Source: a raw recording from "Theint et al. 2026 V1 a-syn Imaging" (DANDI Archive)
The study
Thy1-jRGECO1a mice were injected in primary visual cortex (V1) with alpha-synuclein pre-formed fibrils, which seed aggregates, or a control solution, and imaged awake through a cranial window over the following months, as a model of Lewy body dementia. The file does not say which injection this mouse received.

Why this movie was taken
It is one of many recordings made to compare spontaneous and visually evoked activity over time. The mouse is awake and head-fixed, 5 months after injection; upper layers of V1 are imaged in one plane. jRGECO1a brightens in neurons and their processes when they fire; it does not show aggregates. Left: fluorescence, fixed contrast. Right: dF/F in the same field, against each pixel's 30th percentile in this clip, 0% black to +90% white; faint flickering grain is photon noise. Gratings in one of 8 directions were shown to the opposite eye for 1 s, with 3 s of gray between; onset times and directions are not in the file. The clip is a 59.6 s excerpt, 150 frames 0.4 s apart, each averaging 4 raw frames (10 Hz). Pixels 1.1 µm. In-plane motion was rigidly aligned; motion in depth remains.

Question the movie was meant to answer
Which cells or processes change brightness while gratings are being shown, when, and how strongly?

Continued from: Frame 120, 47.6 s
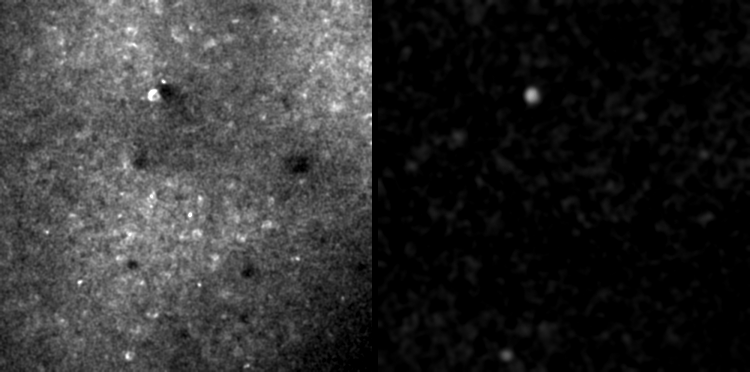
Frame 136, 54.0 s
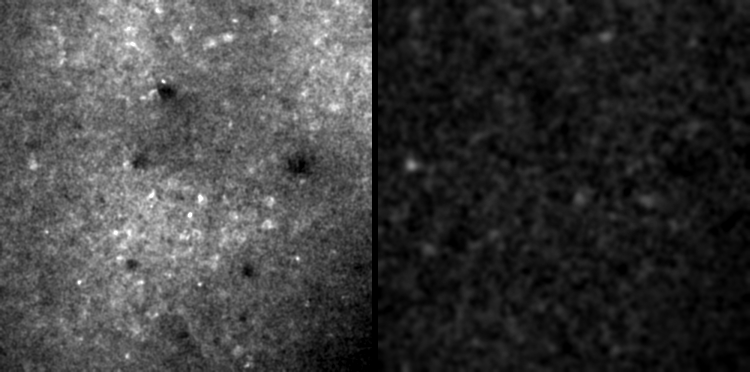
The neuron beside the upper vessel bursts again, then clears its calcium while other cells fire briefly. Its dF/F is down to 7% at 48.4 s, climbs from 48.8 s, saturates at 49.6 and 50.0 s, is about half scale at 50.8 s and weak by 52.0 s. Its decline is much slower than the sensor's own decay, so the neuron probably keeps firing at a falling rate. Its ring stays visible through 54.0 s.

Recruitment around it is sparse and changes quickly. The lower-edge soma (67%) and the one below the right-hand vessel (46%) are raised at 49.2 s, a body left of that vessel at 50.0 s, and a different one beside it with a pair near the middle vessel at 50.8 s. An upper-left soma reaches about 81% at 52.0 s, followed at 52.4 s by one at the top margin (82%) and several central and lower bodies at around half scale. Short bursts in each would suffice.

The neuropil, slightly raised from 50.0 to 51.2 s, falls about 10% below its average at 53.2 s and rebounds to 6% above it at 54.0 s. The vessel-side burst starts at 48.8 s, where the 4 s spacing puts a grating, but at the next slot, 52.8 s, the field is falling and the rebound comes about 1 s later, so the link stays inconsistent.

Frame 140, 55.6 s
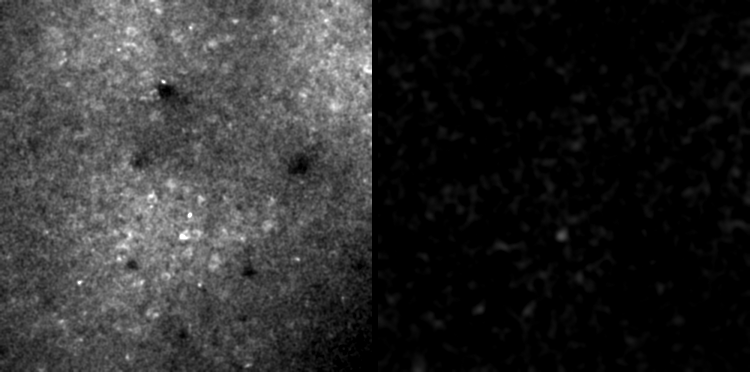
The activity shared across the neuropil dies away here, probably as synaptic drive or arousal falls and axons and dendrites clear their calcium. The diffuse lift holds at 3-6% above average from 54.0 to 54.8 s, is just below average at 55.2 s and about 4% below by 55.6 s. Resting structure barely changes, so this stepwise fall reports a real decline. It is slower than the sensor's own decay, so the drive probably tapers off.

Few cells stand out. A soma near the left edge is about half scale at 54.0 s, weaker at 54.4 s and lost by 54.8 s, as calcium clearance after a few spikes would give. The soma at the top of the central group is weakly raised over the same two frames. A different central body rises modestly only at 55.6 s, perhaps from a few spikes. The neuron beside the upper vessel stays in view as a faint ring with dF/F no higher than about 14%, so it is probably nearly silent here, in contrast to its earlier bursts.

If a grating began at 52.8 s, the lingering lift and its decline fall in gray, which suits a decaying response or spontaneous activity equally well.

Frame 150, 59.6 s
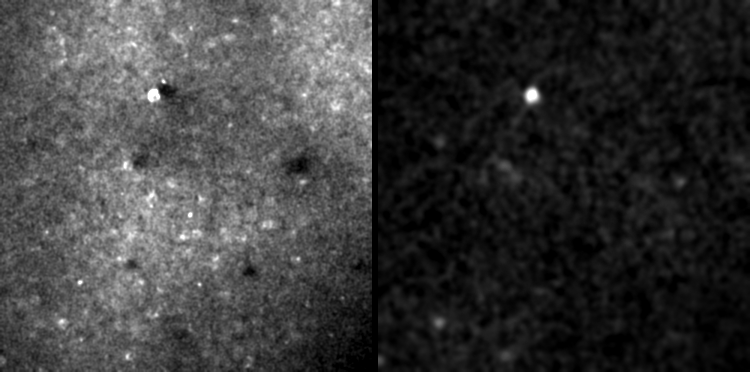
A few neurons fire in turn after a deep quiet moment, ending with another burst in the neuron beside the upper vessel. The neuropil sinks to about 11% below its average at 56.4 s, among the lowest levels of the clip, while resting cells and puncta keep their outlines, so shared activity has probably almost stopped. A soma in the upper left is raised to about half scale at 57.6 s with a small neuropil lift. A body near the top margin rises at 58.4 and 58.8 s to about 50% while the field stays low, fitting a few spikes.

The vessel-side neuron is silent at 58.8 s, although its ring is faintly visible. It reaches about 56% at 59.2 s and saturates at 59.6 s, a rise over two frames that fits spikes adding calcium. The neuropil lifts by only a few percent and a lower-left soma reaches about 42%, so this burst is again mostly this cell's own.

On the 4 s spacing, a grating at 56.8 s could include the upper-left rise, but the vessel-side burst falls in gray. Strong firing in single cells is sparse and irregular, and this neuron's bursts follow no clear 4 s rhythm.

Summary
In this upper layer of V1, spikes open calcium channels, calcium loads jRGECO1a, and clearance dims it again within a frame or two. Strong firing was sparse and passed between scattered somata. Early transients at 0.4-2.8 s reached about 60%. A lower-edge soma saturated at 8.4 s, two others burst at 9.6 s, and a left-edge soma fired again at 14.4 s, followed by weaker firing to about 24 s. The broadest recruitment came at 24.8-26.8 s. The neuron beside the upper vessel then fired almost continuously from 27.2 to 30.0 s, and other cells burst at 33.2-34.8 s. The vessel-side neuron fired again at 36.8, 39.2-40.0, 44.8, 47.2-47.6, 49.6-50.0 and 59.6 s. The neuropil rose and fell together across the field by roughly ±10%, most strongly at 14.4, 33.2 and 38.4-39.6 s, and was lowest at 42.0, 53.2 and 56.4 s. Small constant puncta kept their brightness through these swings, and resting cells stayed visible, so the swings report shared activity, with little sign of depth motion.

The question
The movie answers this in part. The neuropil changes with a 4.0 s rhythm, the strongest period in its signal and the one the protocol predicts; matched random fluctuations reach this in fewer than 1 in 1,000 tries. On average it swings by about 5% of baseline within the cycle and is raised from about 1.6 to 3.2 s after each multiple of 4 s, drifting somewhat later across the clip. The swing is larger where resting fluorescence is brighter, unlike stray screen light. The rhythm was absent in a black-screen recording of this mouse a month later, dominant in two of three other grating recordings and undetected in the third; a second black-screen mouse showed a weak one. Gratings therefore probably drive the neuropil, as in other work where its responses to gratings are more reliable than those of cells (PMC5519560), but onset times are still needed to prove it.

For single cells the link is weaker. The number of active somata shows no 4 s rhythm, and the vessel-side neuron, with the most repeated saturating bursts, shows none. A lower-edge soma rose at 0.8, 8.4, 17.2, 25.6, 33.2, 41.6 and 49.2 s, roughly every second cycle and early in it, reaching 28 to at least 90%. It is the best candidate for a visually driven cell, though it was picked out after the fact.

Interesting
1. The vessel-side neuron fires repeatedly and for long periods, with large bouts ending or peaking near 30, 40, 50 and 59.6 s. It could be unusually excitable or driven by running or slow arousal changes. I am confident of the bursts, since its ring stays visible between them, but not of the cause. Running and pupil logs, earlier sessions and control-injected mice would test this.

2. Neuropil and strong cell firing can separate: neuropil rose at 12.4-12.8 s without strong bursts, and stayed near its average at 36.8 s while one neuron saturated. Shared input to the field may often fail to recruit these cells. My confidence is moderate, because the mesh includes out-of-focus light. Aligning both to stimulus onsets and adding a calcium-independent reference would help.

3. Several small puncta, including one in the central group and one left of the lower-left vessel, stay bright from 0.0 to 59.6 s with little dF/F. They may be sensor in lysosomes, seen with jRGECO1a in other mice (PMC4846379), or lipofuscin; this is tentative, and they cannot be called synuclein aggregates. Emission spectra and later LAMP1 and phospho-synuclein staining could distinguish these.

